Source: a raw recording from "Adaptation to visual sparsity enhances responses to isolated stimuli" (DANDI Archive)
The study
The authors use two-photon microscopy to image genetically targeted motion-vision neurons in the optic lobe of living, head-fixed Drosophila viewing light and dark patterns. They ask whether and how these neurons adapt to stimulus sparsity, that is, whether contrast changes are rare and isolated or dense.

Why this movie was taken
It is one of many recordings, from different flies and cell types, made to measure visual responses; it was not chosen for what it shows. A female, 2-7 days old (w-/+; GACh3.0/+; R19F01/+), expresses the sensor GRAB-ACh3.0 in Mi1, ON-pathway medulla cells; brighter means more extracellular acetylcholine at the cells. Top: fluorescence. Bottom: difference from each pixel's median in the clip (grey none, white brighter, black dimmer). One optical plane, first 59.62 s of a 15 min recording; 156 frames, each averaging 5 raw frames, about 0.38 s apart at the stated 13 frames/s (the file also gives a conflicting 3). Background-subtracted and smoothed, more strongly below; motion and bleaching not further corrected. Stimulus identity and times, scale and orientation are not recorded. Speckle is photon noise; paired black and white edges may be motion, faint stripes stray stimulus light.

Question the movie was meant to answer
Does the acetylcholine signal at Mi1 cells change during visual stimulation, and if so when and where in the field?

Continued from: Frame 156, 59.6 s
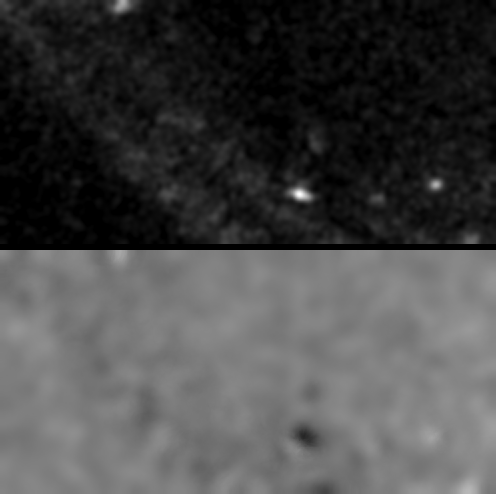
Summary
Mi1 neurons carry the ON signal through the medulla columns. In other work, L1 releases glutamate onto their arbors in layers M1 and M5, light increments reduce it, and Mi1 signals on to T4 from layers M9/10; GABA also helps make the response ON-selective (PMC6845231). GRAB-ACh3.0 on Mi1 membranes reports acetylcholine arriving there, whether from Mi1 or from its neighbours. Here the sensor was high along the Mi1 band at 0.0–0.4 s and fell by 1.2 s. Acetylcholine then probably rose in seven brief episodes about two seconds apart, centred near 4.3, 6.7, 8.6, 10.6, 12.7, 14.6 and 16.6 s, each returning near baseline within about a second. Release probably stopped abruptly and acetylcholinesterase cleared the remainder, although sensor kinetics blur the true time course. The rhythm then stopped. Four later episodes, at 26.5–27.3, 38.8–39.2, 45.0–46.2 and 55.8–56.9 s, swept along the band, separated by quiet stretches and by slow local rises at about 21–26, 35–38 and 53–55 s. Recovery after quiet excludes bleaching as the sole cause of the dimming, though bleaching and tissue movement may affect slow or fine changes.

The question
Yes, the signal changes: it rises along the Mi1 band by roughly 20–70% in brief episodes and returns near baseline between them. Changes fill the two margins, probably arbor layers, and the strands between them, and not the surrounding tissue. The rhythmic episodes cover nearly all columns almost together; the later ones move from one end to the other. Tissue shifts of the size seen would change the band by only a few per cent. The file records no stimulus times, but three other flies recorded in the same way show the seven rhythmic episodes within about half a second of these, and the later surges at similar times; a fourth, noisier fly shows mainly the later ones. A shared visual stimulus is therefore far more likely than spontaneous release. The rhythmic episodes do not weaken steadily (the first is largest, the rest similar), but adaptation to sparsity cannot be judged without the stimulus.

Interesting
1. Waves cross the band in either direction: from the far end to the brightest spot at 26.5–27.3 and 55.8–56.9 s, and the reverse at 38.8–39.2 and 45.0–46.2 s. The last two waves take about 0.8 s. Reversal rules out a fixed order of column latencies and fits edges or bars moving opposite ways across the retinotopic columns. Another fly shows the same four directions at the same times. Confidence is high for the waves, moderate for moving stimuli as the cause. Receptive-field mapping with known stimulus directions would test this.

2. Slow, weak signals preceded some waves: a far-end patch (about 21–26 s) and build-ups confined to the margin facing the compact spots (35–38 and 53–55 s). Slow or partial visual drive, or sustained release from other cholinergic neurons onto one layer, could produce them. Confidence is moderate that they are real, low for the source, because the tissue moved. Silencing Mi1 output, and a mutant sensor unable to bind acetylcholine, would separate Mi1 release, other sources and artefact.

3. In the seven rhythmic episodes the facing margin led the opposite one, and usually the spot end led the far end, each by about a tenth of a second. One layer may receive acetylcholine slightly earlier. The faint excess left on the opposite margin after early episodes was also there before them, so it does not show slower clearance. Confidence is low, since the lead is shorter than a frame. Faster, motion-corrected imaging with a layer marker would test this.

